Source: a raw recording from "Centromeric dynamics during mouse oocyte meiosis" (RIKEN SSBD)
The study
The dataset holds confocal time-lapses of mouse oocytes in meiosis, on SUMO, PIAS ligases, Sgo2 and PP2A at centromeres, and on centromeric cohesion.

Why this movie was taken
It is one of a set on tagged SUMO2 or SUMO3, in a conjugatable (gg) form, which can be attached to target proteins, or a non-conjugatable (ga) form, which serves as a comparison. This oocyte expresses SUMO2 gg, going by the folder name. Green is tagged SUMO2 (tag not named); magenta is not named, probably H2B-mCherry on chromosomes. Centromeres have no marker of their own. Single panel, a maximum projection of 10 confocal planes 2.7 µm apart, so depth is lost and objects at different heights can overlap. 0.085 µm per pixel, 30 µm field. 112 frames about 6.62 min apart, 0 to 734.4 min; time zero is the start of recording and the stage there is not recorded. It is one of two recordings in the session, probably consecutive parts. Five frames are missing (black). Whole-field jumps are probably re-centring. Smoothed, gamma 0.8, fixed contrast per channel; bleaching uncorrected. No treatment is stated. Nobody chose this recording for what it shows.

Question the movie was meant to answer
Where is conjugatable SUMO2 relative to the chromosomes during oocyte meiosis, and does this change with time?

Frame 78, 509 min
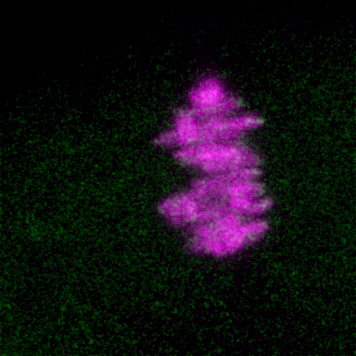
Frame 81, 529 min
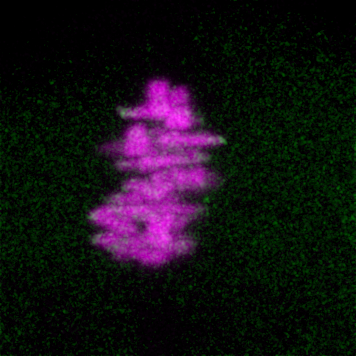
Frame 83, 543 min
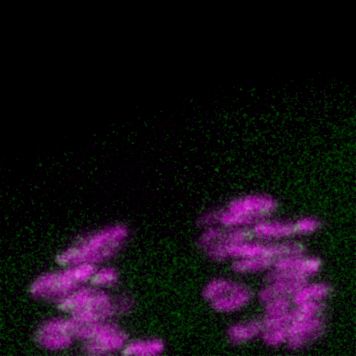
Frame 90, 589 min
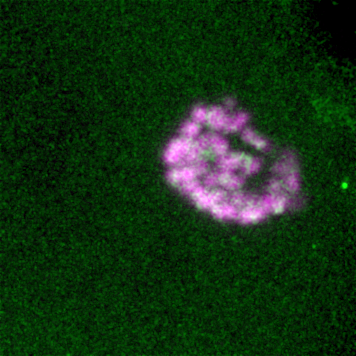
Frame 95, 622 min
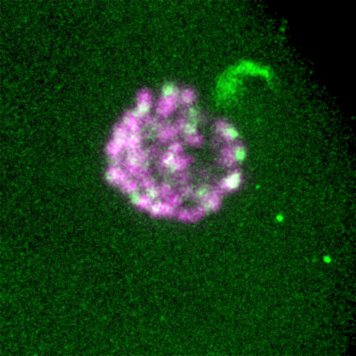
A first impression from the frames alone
A transient SUMO2 crescent forms off chromatin after anaphase I and vanishes within one interval. Frames: a haze at 589 min becomes a bright, frayed crescent several micrometres long at 595 to 622 min, curved at 622 min, and is gone at 629 min while the chromosome patches continue to brighten. No midzone enrichment was seen in early anaphase. Inference: it could be a midzone or midbody remnant, a polar body ring, or an acentriolar spindle pole. The sudden loss could mean disassembly, abscission or movement out of the imaged depth. The background does not explain it, and SUMO2 at such a structure could point to conjugates in oocyte cytokinesis.

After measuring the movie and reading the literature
A brief SUMO2 crescent after an egg's division
In the one SUMO2-expressing mouse egg seen to divide (1 of 1), a tagged SUMO2 signal formed a 5–6 micrometre crescent between the chromosomes that stayed and the departing polar body for about half an hour and then fell below detection; what the structure is was not tested.

When a mouse oocyte finishes meiosis I it pushes half its chromosomes into a polar body, and a microtubule bridge briefly joins the two cells. The identity of what follows was not tested: there is no tubulin, midbody or membrane marker, and no second dividing SUMO gg oocyte among the five other movies opened.

In this oocyte the chromosome sets are first apart at frame 83 (543 min). Tagged SUMO2 is then on chromosomes, with no discrete midzone signal. It rises on the retained chromosomes and, in five of five frames from 91 to 95, also marks a separate crescent beside them. The crescent covers 7-14 um2, is 5-6 um long, and is 2.7-4.6 times brighter than cytoplasm with little red. It lies on the side of the departed set, 8.5-10.2 um from the retained set and roughly along the division axis. That axis is uncertain by at least 10 degrees, because the departed set leaves the field by frame 86.

It flickers, moves toward chromatin, and drops below detection at frame 96, leaving at most a haze at the chromatin edge. Projection cannot create the signal, but it hides depth, and planes 2.7 um apart could produce the flicker and the apparent loss.

A late midzone or bridge remnant fits best, at about even odds. The oocyte midbody cap is complete at 1:00 and gone by 2:20 after anaphase onset. Several facts speak against it: midzone proteins load at anaphase onset but this does not, the published cap lies across the bridge, its MKLP1 persists as a remnant, and the crescent drifts toward chromatin. A tag aggregate or membrane material is the main rival, since other bright green bodies occur in these cells. A pole is less likely: weak pole-side patches exist in metaphase I here and in L25, but the retained set's pole should face the egg interior.

The only other dividing oocyte, SUMO3 ga L5, shows no crescent (0 of 1). A spike-in was recovered 8 of 8 at the brightest strength but 1 of 8 at the weakest, and L5 differs in isoform as well as conjugatability, so dependence on conjugation is not shown.

SUMO at midbodies is stated for somatic cells, and SUMO occupies the early anaphase central spindle in worm oocytes. Endogenous SUMO-2/3 in mouse oocytes was reported only on chromosomes at anaphase I. I found no report of a late SUMO structure like this in mouse oocytes, but the source paper could not be opened. It is a sound single observation that needs repeats and one marker.

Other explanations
(1) Tag aggregate, condensate or vesicle/membrane material passing through: about 0.25. For: n = 1; other bright green bodies in this cell (f1-2; puncta f90-100) and in GV-stage SUMO2 movies; cytoplasmic SUMO2 is rising (median 13 at f82 to 55 at f95); it approaches chromatin. Against: frayed 5-6 um shape over 5 frames, position toward the departed set. (2) Spindle pole or MTOC material: about 0.13. For: weak patches about 12-15 um to either side of the metaphase I plate (f35-49, both sides by eye in f43 and f48) and about 9-10 um on opposite sides in L25. Against: the retained set's own pole should be on the egg-interior side, and those patches are 1.5-2.9 um2. An early metaphase II pole is not excluded. (3) Polar body ring, membrane fold or autofluorescent debris: about 0.1. For: its outer part comes within 1.8 um of the cell edge at f91. Against: its centre is mostly 3-5 um inside the edge. Autofluorescence was not testable. (4) Processing artefact: about 0.02. Maximum projection cannot invent the green signal, but it can overlay objects at different depths, so 'between chromosomes and edge' is a two-dimensional statement and the curved outline could be a projected sheet or tube. The flicker and the loss could come from 2.7 um sampling or exit from the stack. Cause of loss (disassembly, abscission, withdrawal to chromatin, depth) cannot be separated.

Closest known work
Nearest: PMC7390632 (opened by passage) states that SUMO accumulates at the midbody in cytokinesis and that KIF4A SUMOylation promotes abscission, in human somatic cells. What is left as new is only a late, transient, off-chromatin SUMO2 signal in one mouse oocyte after anaphase I. PMC10654508 (opened): mouse oocyte midbody with a transient cap; same cell type and similar timing; SUMO not studied in the parts read; cap geometry differs. PMC11496499 (opened): endogenous SUMO-2/3 in fixed mouse oocytes, on chromosomes only at anaphase I; agrees with our early frames; telophase not among its listed stages. PMC6679583 (opened by passage): C. elegans oocytes, GFP::SUMO in the central spindle in early anaphase, leaving in late anaphase; opposite timing. PMC9194678 (opened by passage): SUMO and PML in mouse oocytes, no midbody result in the passages. PMC4616058 (abstract only): SENP3 on mouse oocyte spindles. PMC2265688 (abstract only): review of SUMO in mitosis and cytokinesis.

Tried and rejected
Chromatin crosstalk (red too low). Black frame or gross focus jump at the loss (chromosome registration r 0.965 for f94-95, 0.943 for f95-96); this is a drop, and it does not exclude a local depth change. General rise of cytoplasmic green (smooth rise, crescent 2.7-4.6x above it). Earlier precursor at f84-89 (no discrete object in smoothed maps, a check, but the field cuts parts of the region). L5 as a full negative control (1 of 8 at the weakest spike-in; different isoform and conjugatability). Transverse midbody-cap geometry (within the axis uncertainty).

